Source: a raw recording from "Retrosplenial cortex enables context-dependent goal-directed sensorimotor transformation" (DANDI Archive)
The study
Thirsty head-fixed mice learn to lick for water within 1 s of a 3 ms deflection of one whisker, but only during one of two background noises, which alternate every 20 trials. Licking after a 10 ms tone is always rewarded. The authors ask how context changes the flow of cortical activity from sensation to movement.

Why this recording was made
It is one of many task sessions, not chosen for what it shows. Awake mouse PB176 (female, C57BL/6) has its left dorsal cortex imaged by widefield fluorescence through the cleared skull. The marker is jRGECO1a (line inferred): brighter means more neuronal population calcium, but blood volume also alters brightness. Single cells are not resolved. One dF/F panel, black -3.8% to white +8.6%, relative to each pixel's 25th percentile; no haemodynamic, motion or bleaching correction. Anterior right, lateral up, midline along the bottom; the top right corner is outside the brain. 200 frames, 0-29.85 s, each averaging 15 raw frames (0.15 s); pixels 27.8 µm. Pink noise (whisker unrewarded): whisker deflection 2.9 s, first lick ~3.3 s, no water; no-stimulus trial 11.1 s, no lick response; whisker deflection 21.2 s, first lick ~21.4 s, no water. Other movements are not listed.

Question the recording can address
Does cortical fluorescence change around whisker deflections, licks and the no-stimulus trial, where and when?

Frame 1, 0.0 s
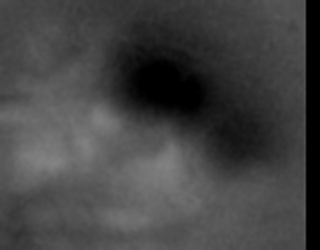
This is the left dorsal cortex of an awake mouse, where sensory areas exchange signals with motor areas across the same sheet. A whisker deflection normally travels through brainstem and thalamus to the whisker barrel cortex, then reaches secondary somatosensory and whisker motor cortex within tens of milliseconds. In other licking tasks, frontal and tongue-jaw motor areas help turn such input into licking. jRGECO1a reports the summed calcium of many neurons and their processes, so each 0.15 s frame blurs the fastest steps of that relay. Two deflections will arrive in the unrewarded noise, each followed by licking, with a no-stimulus trial between them as a comparison.

At this moment, before any listed event, the cortex is already unevenly active. A lateral, mid-to-anterior territory, probably orofacial somatosensory cortex, is at or below the bottom of the display range, and a weaker trough extends anteromedially toward probable frontal or tongue-jaw motor cortex. Medial and posterior cortex sits moderately higher. The paired lateral and frontal lows could reflect a quiet mouth network, perhaps after earlier licking, but extra blood absorbing light after previous activity could produce the same trough. One frame cannot separate these.

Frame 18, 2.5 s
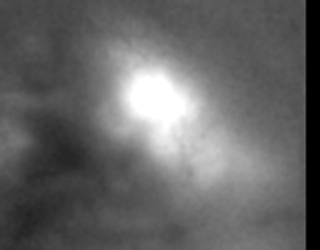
The lateral sensory cortex between the whisker and tongue-jaw territories, probably the snout-lip and anterior barrel region, has burst into strong activity about 0.35 s before the whisker deflection, so the stimulus cannot have caused it. The earlier trough here had filled by 0.9 s, and a modest focus at its posterior edge peaked near +4% at 1.2-1.4 s, faded by 1.7 s and returned from 2.1 s. In a single 0.15 s step the territory then went above the display range, with a weaker band reaching anteromedially into frontal cortex.

So fast a brightening fits synchronous neuronal calcium entry better than a slower change in blood volume. A face or forelimb movement could drive the linked areas together, but no movement is reported. Large, slow, synchronous fluctuations are also normal in barrel cortex of still, awake mice (PMC10263341), so internal activity fits equally well. Both areas are bright by 2.5 s, so their order is not resolved. Posteromedial cortex has dimmed, possibly through reduced activity. The coming deflection will land on an already active cortex, so its baseline will not be quiet.

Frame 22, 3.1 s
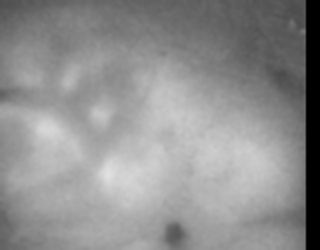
The whisker deflection at 2.9 s now appears to reach cortex, on top of activity already under way. The snout-lip sensory burst weakens by 2.7 s, then exceeds the display ceiling again by 2.9 s while frontal cortex also brightens. That frame straddles the stimulus, so this second burst cannot be assigned to it.

By 3.0 s a compact new focus stands out at the posteromedial side of the whisker territory, probably the deflected whisker's barrel column receiving thalamic input. Its rise above its surroundings is abrupt, completed within one 0.15 s step. A fainter patch posterolateral to it, clearer at 3.1 s, lies behind the expected secondary somatosensory cortex, in probable temporal or higher visual cortex, so it is not good evidence of the usual relay. A medial focus, probably parietal or trunk-hindlimb cortex, climbs to about +6%, and probable visual cortex brightens too, while the earlier burst subsides into a broad rise.

Frontal cortex, strongest near the anterolateral motor area and adjoining tongue-jaw motor cortex, is active before the first detected lick at 3.3 s, consistent with lick preparation but beginning too early to be purely whisker-driven. The widespread rise suggests arousal or body movement; the area outside the brain also flickers slightly, which fits real movement.

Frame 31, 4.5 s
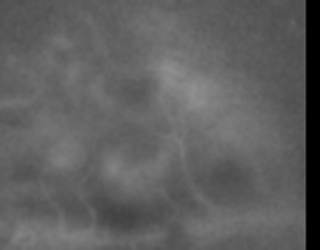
The cortex moves from a broad active state around the first lick into a smooth decline, then a separate sensory rise. At 3.3 s, near that lick, the anterolateral orofacial strip and the medial, probably trunk-hindlimb, area are strongest and frontal cortex remains bright, fitting licking plus body movement. The barrel focus is already fading, as expected after a 3 ms deflection. By 3.6 s frontal and orofacial signals have dropped, while the medial area and the small posterolateral patch persist.

The abrupt jumps seen at 2.4-3.0 s also cease: the average change between samples falls from about 2% to 0.4%. In other work whisking suppresses slow synchronous fluctuations in barrel cortex (PMC10263341), so the mouse has probably entered a more alert, moving state.

At 3.9 s activity reappears near the barrel column and by 4.2 s, at about +4%, fills the territory between it and the orofacial strip. No second deflection is listed; self-generated whisking or face movement could feed many columns at once. By 4.5 s this territory is darker than its surroundings, leaving weaker anterolateral activity.

Reduced activity could explain that trough and the new medial and frontal lows. A delayed blood response may contribute, but the vessels that now stand out do not establish it, because they were already visible at 4.1-4.4 s while this tissue was bright.

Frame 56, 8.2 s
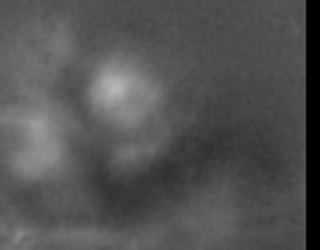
With no listed stimulus or lick, rapid regional bursts and lulls resume, probably internally generated activity of quiet wakefulness, although unlisted whisking or body movement is possible. At 4.6 s lateral barrel cortex bursts to about +6%; the patch decays by 5.1 s, when a posterior, probably visual, focus is also lit, and both territories are dark by 5.7 s. At 6.3 s a trough links barrel and frontal cortex while posteromedial, probably retrosplenial, cortex is brighter. Barrel-orofacial cortex flashes back at 6.4 s, then falls with tongue-jaw sensory and motor cortex into a deeper trough at 6.8-6.9 s, reaching the display floor. At 7.0 s medial cortex rebounds to above +4%, including the probable trunk-hindlimb area, while barrel cortex stays low. The pattern flattens by 7.7 s, then barrel and visual foci return together at 8.2 s above a dark medial-to-frontal band.

Such sub-second rises favour neuronal calcium; the troughs probably mix reduced firing with some blood absorption, but the 6.3-6.9 s reversals are too quick for blood alone. Barrel activity recurring without deflection means a whisker-cortex burst alone cannot identify a whisker response. These bursts are broad and centred anterolateral to the compact 3.0 s focus, which rests on its position as well as its timing.

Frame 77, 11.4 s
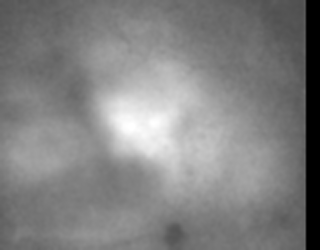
At the no-stimulus trial, sensory cortex bursts without a whisker deflection or lick response. At 11.1 s the barrel-orofacial border jumps from near baseline to the display ceiling within one 0.15 s step. By 11.4 s the strongest activity has moved medially to the border between barrel and probable forelimb cortex, at about +7 to +8%, with weaker orofacial, frontal and visual activity; probable trunk-hindlimb cortex reaches only about +3%. With no stimulus to drive it, this is probably an internally generated burst or one tied to an unlisted face or forelimb movement. An orofacial focus at 10.8 s had already faded by 10.9 s, so the 11.1 s onset coincides with the trial marker but also resembles earlier unprompted bursts. Frontal activity without licking shows that this signal alone does not predict a lick.

Earlier, visual cortex peaked at 8.4 s, then it and barrel cortex collapsed by 8.7 s. An orofacial-frontal trough followed at 8.9 s while retrosplenial cortex stayed active. Visual cortex reached its deepest trough at 9.3 s, as orofacial and frontal cortex brightened, and had recovered by 9.9 s. A band from the barrel-orofacial border into forelimb cortex then burst to about +6% at 10.2 s. Such rapid recovery favours brief neuronal lulls over blood absorption alone.

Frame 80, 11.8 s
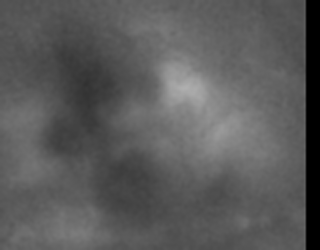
The barrel-forelimb burst ends abruptly: most neurons in this territory probably stop firing together within a few tenths of a second, and calcium is pumped out or buffered. At its centre the signal falls from the display ceiling at 11.4 s to about +1% by 11.8 s. That speed approaches jRGECO1a's own decay, measured at about 0.1-0.4 s to half in other mice (PMC6181368), so firing probably dropped sharply rather than tapering; rising blood volume alone would usually be slower, though it could add to the dimming.

The collapse is uneven. Visual cortex fades first, by 11.6 s, forelimb cortex holds near +5% until 11.7 s, and an anterolateral, probably orofacial sensory, focus stands out at 11.7 s and survives at 11.8 s with a weaker frontal patch. The balance therefore shifts anteriorly, perhaps as face movement replaces forelimb movement, or through internal switching or slower local decay. Barrel and medial cortex become troughs, while posteromedial, probably retrosplenial, cortex recovers slightly. No lick response is listed, so this residual orofacial-frontal activity again does not specify licking.

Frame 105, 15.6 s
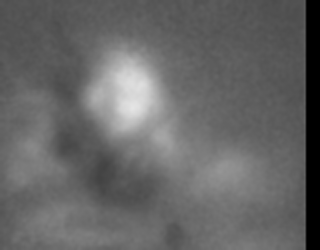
With no listed stimulus or lick, bursts and lulls move among orofacial, visual and whisker cortex, ending in a strong barrel burst at 15.6 s. Orofacial and forelimb cortex reactivate near +5% at 12.2 s. Visual cortex rises by 12.4 s while barrel and limb cortex fall into a trough at 12.6 s; within one 0.15 s step the barrel-orofacial border then bursts close to the display ceiling at 12.8 s. Visual cortex peaks near 13.1 s alongside retrosplenial cortex and a compact spot at the site of the 3.0 s barrel focus, although no deflection occurred, so that site can light up unprompted.

At 14.1 s tongue-jaw sensory cortex is strongly active while trunk-hindlimb cortex is silent, and by 14.4 s a curved band joins barrel and forelimb cortex. Visual cortex is low for most of 14.3-15.5 s; blood could deepen this trough.

At 15.4 s medial and posterior cortex drops almost wholly to or near the display floor. One step later the lull has ended and the barrel field is at about +7%. Clearing blood could not act so fast, so neurons probably fell silent and resumed together. A weaker frontal focus lies between whisker and anterolateral motor cortex. Self-generated whisking could engage sensory and motor cortex together, but rebound from the lull fits the timing well. Whisker cortex needs no deflection to respond this strongly.

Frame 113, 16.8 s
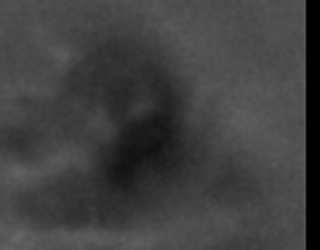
The barrel cortex burst shuts off as activity passes to the midline, and sensory cortex then sinks into a widespread quiet state with no listed event. The barrel field is still strongly active at 15.8 s, now with two stronger patches, but by 16.1 s it has dropped from roughly +6% to near +1.5%. As after the 11.4 s burst, so steep a fall suggests that most active neurons stop firing together.

Activity does not vanish everywhere at once. Retrosplenial cortex along the midline becomes the strongest area at 15.9 s, near +5%, with limb and medial frontal cortex close behind at about +4%; all weaken by 16.1 s. From 16.4 s a trough opens at the forelimb-orofacial border, then spreads into barrel cortex, while visual cortex brightens briefly at 16.6 s before fading.

By 16.8 s the trough is deepest in limb cortex, medial and anterior to the burst's centre. Blood arriving about a second after the burst may darken barrel cortex, but this offset suggests that reduced firing contributes too.

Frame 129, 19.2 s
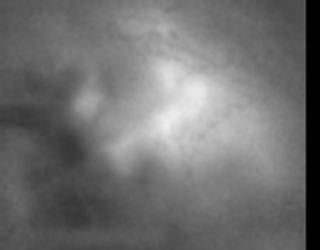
Posterior cortex falls into the deepest and widest lull so far, then activity alternates rapidly between posterior and anterior territories, ending in a strong orofacial and probable forelimb burst two seconds before the next deflection. At 17.0 s visual, retrosplenial, barrel and trunk-hindlimb cortex are near or below the display floor together. Within one 0.15 s step visual, posteromedial and barrel cortex return to about +3% or more, while trunk-hindlimb cortex stays low until 17.4 s. Clearing blood could not reverse so fast, so neurons probably fell silent and resumed firing together. By 17.6 s the barrel centre is a trough again.

Barrel cortex has another deep low at 18.2 s. The orofacial focus strengthens by 18.5 s, and at 18.6 s visual and posteromedial cortex drops to the floor, only to burst above +5% at 18.8 s while barrel and frontal cortex are low. By 19.1 s visual and trunk-hindlimb cortex is dark again, and by 19.2 s orofacial, forelimb and frontal areas are strongly active, with a small focus at the posterior barrel edge. The mouse may begin a face or forelimb movement, but repeated lull and rebound points to internally generated switching. No lick is listed, so this again resembles lick-related activity without identifying licking.

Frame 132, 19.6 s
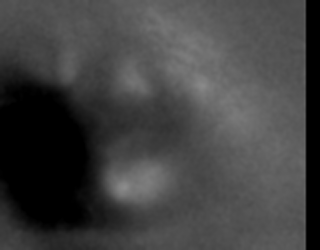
The orofacial-forelimb burst breaks up within 0.4 s, and posterior cortex falls into another deep lull, second in extent so far only to that at 17.0 s. The limb side fades first, leaving a strong anterolateral, probably orofacial, strip with weaker frontal activity at 19.4 s. Both subside by 19.5 s, while a medial, probably trunk-hindlimb, focus peaks and then weakens by 19.6 s. If this is movement, it may be shifting from forelimb and face to trunk or hindlimb, though internal switching would look similar.

Barrel cortex becomes a trough at 19.5 s, then partly recovers in a small patch as the low spreads medially and anteriorly. Probable visual cortex, already low at 19.4 s, lightens slightly in places, then drops below the display floor by 19.6 s, along with adjoining posteromedial cortex. Blood arriving after the 18.8 s visual burst could deepen this trough, but so abrupt a final step, like those at 17.0 and 18.6 s, suggests that many neurons fall silent together. No event is listed.

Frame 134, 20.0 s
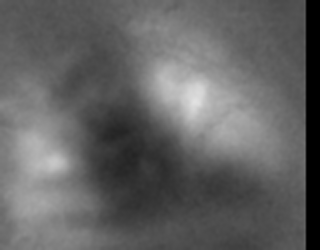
Posterior cortex ends its deep lull almost at once, then strong activity shifts to anterior face and frontal areas. Visual and posteromedial, probably retrosplenial, cortex climb from below the display floor to well above their surroundings between 19.6 and 19.8 s. Clearing blood would be too slow, so this strengthens the view that many neurons had fallen silent and now resume firing together, perhaps in a rebound from shared inhibition or reduced excitatory drive.

Barrel cortex fires a brief, two-peaked burst at 19.8 s but is low by 20.0 s, a fall so steep for jRGECO1a that slight brain motion may add to it. Meanwhile the orofacial strip, bordering a deep trough at 19.8 s, becomes strongly active by 20.0 s together with probable tongue-jaw motor cortex. A visual focus persists, while limb and trunk cortex goes quiet. Whisking followed by face movement could produce this order, as could internal switching. No lick is listed, and the deflection is still 1.2 s away.

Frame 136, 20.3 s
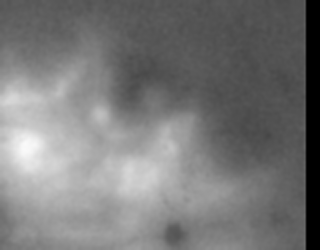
Activity swings back from the face areas to a posteromedial network of limb, trunk and visual cortex. Limb and trunk neurons leave their lull together: a compact patch jumps from about -1.8% to near +5% by 20.1 s, then by 20.3 s joins a band reaching anterolaterally, probably into forelimb cortex. Blood clearance is unlikely to produce so fast a jump.

Visual cortex does not switch off; it strengthens from frame to frame and nears the display ceiling, with smaller foci along its lateral border. One compact spot at the posterior barrel edge sits where the 3.0 s focus appeared and rises just as abruptly above its surroundings. No deflection has occurred, so a focus at this column is not by itself proof of a stimulus response. The orofacial strip and probable tongue-jaw motor cortex fade by roughly half by 20.1 s and to near baseline by 20.3 s, so that state ended without a listed lick.

The mouse may be passing from face to limb or body movement, though internal switching between networks remains possible. The small round spot near the midline that stays dark is probably a skull or vessel feature near bregma, not silent neurons. Deflection is 0.9 s away.

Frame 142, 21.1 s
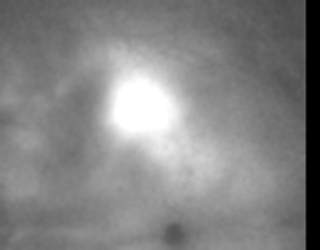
Whisker and adjoining face cortex enters a series of bursts before the deflection, so the strong response at 21.1 s cannot be credited to the stimulus alone. The trough along the probable barrel-orofacial border fills by 20.4 s and becomes an active focus at 20.6 s. Activity then extends anteromedially, probably into forelimb cortex, and concentrates in a stronger focus at 20.9 s. That weakens by 21.0 s, leaving an anteromedial remnant, before nearly the same territory exceeds the display ceiling at 21.1 s.

This final frame may straddle the 21.2 s deflection: thalamic input could add to an already excitable cortex, but another self-generated pulse is equally possible. Rhythmic whisking or internal bursting could explain the pulses, though sampling is too coarse to establish a rhythm.

Visual cortex peaks at 20.4 s and fades by 21.1 s, while a posterior barrel strip becomes low, perhaps through local inhibition. A weaker band reaches frontal cortex before any listed lick.

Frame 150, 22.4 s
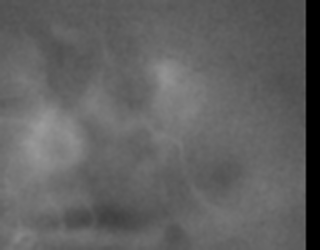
Frontal cortex, strongest near the anterolateral motor area, joins the whisker-face burst around the first lick, and this linked state then decays. At 21.3 s the sensory burst has mostly dropped below the ceiling and retreated posterolaterally into barrel cortex, while a separate frontal focus near +6% has appeared. The deflection could have triggered it, but pre-existing activity could too, and its averaging window overlaps the 21.4 s lick. The edge of the burst rises sharply where the 3.0 s focus stood, just as its anterior part fades. This is a plausible input to the deflected whisker's column, but the surrounding burst keeps it from standing out as a separate focus.

The sensory focus is gone by 21.6 s; frontal activity declines more slowly, to near +2% by 22.1 s. As after the first lick, abrupt jumps cease for about a second, fitting an alert or moving state. Probable visual cortex brightens, peaking near 21.8 s, while posterolateral, perhaps auditory, cortex dips and recovers by 22.4 s.

At 22.4 s frontal and barrel-face cortex have sunk back toward baseline and vessel branches show. A midline trough appears within about 0.2 s, which fits a retrosplenial lull or slight brain motion better than blood alone.

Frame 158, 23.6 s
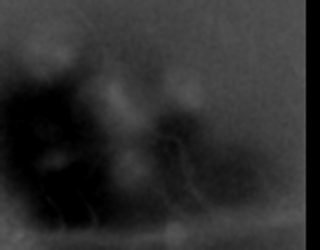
Posterior cortex switches off, on and off again in under a second, probably as synchronized lulls in firing, and the calm after the lick ends. Probable visual cortex strengthens moderately to 22.8 s beside smaller barrel and orofacial foci. At 22.9 s a low opens inside it while limb and medial cortex darkens, and by 23.1 s visual and posteromedial, probably retrosplenial, cortex are near or below the display floor. By 23.4 s both have recovered, with activity along the midline, but by 23.6 s most of this territory is dark again. Blood could deepen the lows but cannot easily reverse so fast; slow-wave-like synchrony of quiet wakefulness is possible.

The first lull coincides with a strong burst at the barrel-orofacial border, which has moved posteriorly into barrel cortex by 23.2 s at about +5% and fades by 23.6 s as frontal and limb areas sink. Whisking or internal switching could drive it; no event is listed. Barrel cortex is thus active while its posterior neighbours are silent, so the lull is regional rather than a whole-hemisphere state.

Vessels stand out whenever surrounding tissue darkens and vanish posteriorly when it recovers, so their visibility tracks tissue brightness and is not evidence of a blood response.

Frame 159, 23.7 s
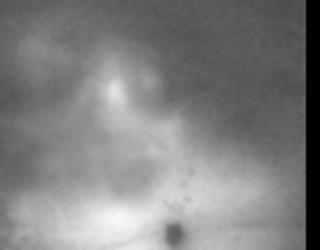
Medial cortex rebounds from its lull almost all at once, probably as neurons that fell silent together resume firing together. Within one 0.15 s frame, retrosplenial cortex along the midline climbs from well below baseline to near the display ceiling, and a band through limb and medial frontal cortex reaches about +5%. Probable visual cortex leaves the display floor but gets only to mid-range, so the rebound favours the midline. Clearing blood could not act this fast. The tongue-jaw territory changes by less than 3% and the round midline spot barely at all, which argues against a whole-field light artefact and supports reading that spot as a fixed, non-neuronal feature; slight motion may sharpen vessel edges.

A compact barrel focus grows from a weak patch that had persisted through the lull. It lies about 0.8 mm anterolateral to the 3.0 s focus and comes 2.5 s after the deflection, so it is unlikely to be a response of the deflected whisker's column. Body movement, whisking or arousal could drive the wider rise, as could an internally generated active state.

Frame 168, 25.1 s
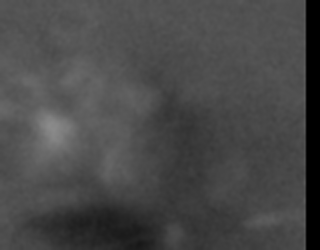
The midline burst widens, then limb and trunk cortex takes over from it and visual cortex in turn takes over, with no listed event. Retrosplenial activity holds near the display ceiling through 23.9 s while limb-trunk and frontal cortex join, giving one of the broadest active states of the recording. By 24.0 s the midline and medial frontal signals have collapsed, while a compact limb-trunk territory stays at about +7%, strongest at its posterior edge. Its signal then tapers over roughly a second, unlike the abrupt shut-off at 11.8 s, so its neurons probably reduce firing gradually. Visual cortex strengthens as it fades, peaking near +6% at 24.8 s, then shrinks to a small focus by 25.1 s. Abrupt jumps pause from 24.2 s, as they did after the licks, so a change of alertness or a body movement may have occurred; internal switching remains possible.

Retrosplenial cortex drifts below baseline and is deepest at 25.1 s, largely where it was brightest 1.3 s earlier. That delay and location fit blood arriving after the burst better than the earlier sudden lulls, though reduced firing may add to it. The round midline spot now looks brighter than its surroundings while barely changing itself, again fitting a non-neuronal feature.

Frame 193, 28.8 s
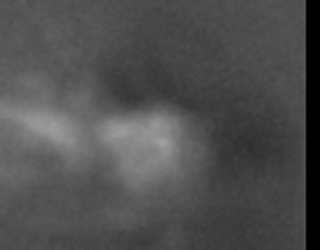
Cortex drops into one of its most widespread lulls, then flickers back territory by territory, ending with limb and trunk cortex active beside a visual strip. Visual cortex falls first, to near the display floor at 25.4 s, and briefly recovers. At 25.6 s frontal, barrel, limb and visual areas are low together, sparing only small foci at the posterior barrel edge and in limb-trunk cortex. Most areas recover within one 0.15 s step, so this was probably a shared pause in firing rather than blood, and posterior cortex dips again at 26.1 s.

At 26.4 s barrel, orofacial and adjoining frontal cortex burst together, reaching about +6% in tongue-jaw sensory cortex from below baseline one step earlier. By 26.7-27.0 s nearly the same orofacial-frontal band is silent, near -3%, while posterior cortex and, by 27.0 s, limb cortex are active. It is back above baseline by 27.2 s. Joint rises and falls suggest shared drive or strong coupling. Barrel-orofacial cortex is active at 28.2-28.4 s, and by 28.8 s it has traded places with limb cortex across their border.

Movement passing between whiskers, face and limbs could produce this, but the speed and repeated joint silences resemble the internally generated alternation seen before 21 s. No event is listed.

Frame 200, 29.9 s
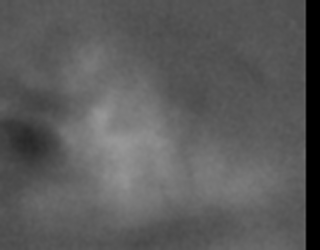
Whisker cortex goes from a local lull to one of the recording's strongest bursts without any listed stimulus. At 28.9 s limb-trunk activity shrinks to a small spot and the orofacial strip rises beside a barrel trough. The trough is deepest at 29.2 s, about -3%, with medial frontal cortex low too; one 0.15 s step later the barrel field is near +6%. It exceeds the display ceiling at 29.6 s, then spreads medially and falls to about +2% by 29.9 s.

A separate medial frontal patch, probably whisker motor cortex, grows with it, while visual cortex drops sharply, partly recovers and dips again. The paired barrel and frontal activity fits self-generated whisking through their reciprocal connections, but the joint low just before it makes internally generated rebound at least as likely.

So fluorescence does change around the deflections, licks and no-stimulus trial, but similar bursts occur without listed events. The compact barrel focus at 3.0 s remains the best stimulus-response candidate; the same site also rises just after the second deflection, though within a burst. That site lights up unprompted too, at 13.1 and 20.3 s, and frontal activity does not specify licking. Separating task signals from ongoing activity needs many trials and movement records.

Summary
Dorsal cortex links sensory areas to frontal motor areas. Whisker input normally passes through the thalamus to barrel cortex, then to frontal networks that can help drive licking. jRGECO1a shows this sheet was rarely quiet. Lateral sensory and frontal cortex rose from a trough (0.0 s) to a strong burst at 2.5 s, before the first deflection. A compact probable barrel focus followed at 3.0 s, with orofacial, medial and frontal activity around the lick at 3.3 s. A barrel-orofacial burst at the no-stimulus trial (11.1 s) moved to the barrel-forelimb border (11.4 s). Unprompted bursts came at 12.8 and 15.6 s, and the deepest lull, over posterior and medial cortex, at 17.0 s. Activity then alternated between visual and anterior areas (18.5-20.3 s). Whisker-face bursts preceded and spanned the second deflection, with a frontal focus at 21.3 s. Further lulls and rebounds followed (22.9-23.7 s, 25.6 s), then another barrel burst (29.6 s). Abrupt jumps paused for about a second after each lick. Internally generated activity of quiet wakefulness probably drove much of the alternation; movement could contribute, and blood probably deepened some troughs.

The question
Partly. Fluorescence changes around every listed event, but the movie cannot assign most changes to them. The best stimulus candidate is the compact posterior barrel focus at 3.0-3.1 s, which rose more abruptly above its surroundings than at any other time. The same site rose just after the second deflection (21.3 s), inside an ongoing burst, and after both deflections in another session of this mouse. It also lit up unprompted at 13.1 and 20.3 s, so single trials stay uncertain. Around the first lick, orofacial, medial and frontal areas were active, but frontal activity had begun earlier; at 21.3 s frontal cortex rose near the second lick. The no-stimulus trial coincided with a barrel-orofacial burst (11.1 s) without licking. Comparable unprompted bursts occurred at 12.8, 15.6, 19.2 and 29.6 s. With only the unrewarded noise, context effects cannot be assessed.

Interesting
1. Posterior cortex repeatedly went dark and recovered within a few tenths of a second (17.0, 18.6-18.8, 19.6-19.8, 22.9-23.7 s). This could be synchronized silence and rebound during quiet wakefulness, interrupted when the mouse licks: jumps shrank after both licks. I am fairly sure the fast changes are neuronal, because regional one-step jumps reached nearly 10% here but under 2% in a calcium-insensitive mouse; the state reading is less certain. Simultaneous electrode, pupil and whisker recordings would test it.

2. Barrel cortex and a frontal patch brightened together without a listed event (15.6 and 29.6 s), each time just after a lull. The patch is probably whisker motor cortex at 29.6 s, and between whisker and anterolateral motor cortex at 15.6 s. Rebound, internal coupling or self-generated whisking could explain this; I am moderately sure of the pairing, less of the cause. High-speed whisker video and silencing either area would separate them.

3. Orofacial and frontal cortex co-activated without a listed lick (19.2 and 20.0 s). This could reflect other face movement, withheld licking or a shared internal drive. Confidence in the co-activation is high, in its meaning low. Jaw, tongue and forelimb video or muscle recordings across many trials could show whether a separate pattern predicts licking.

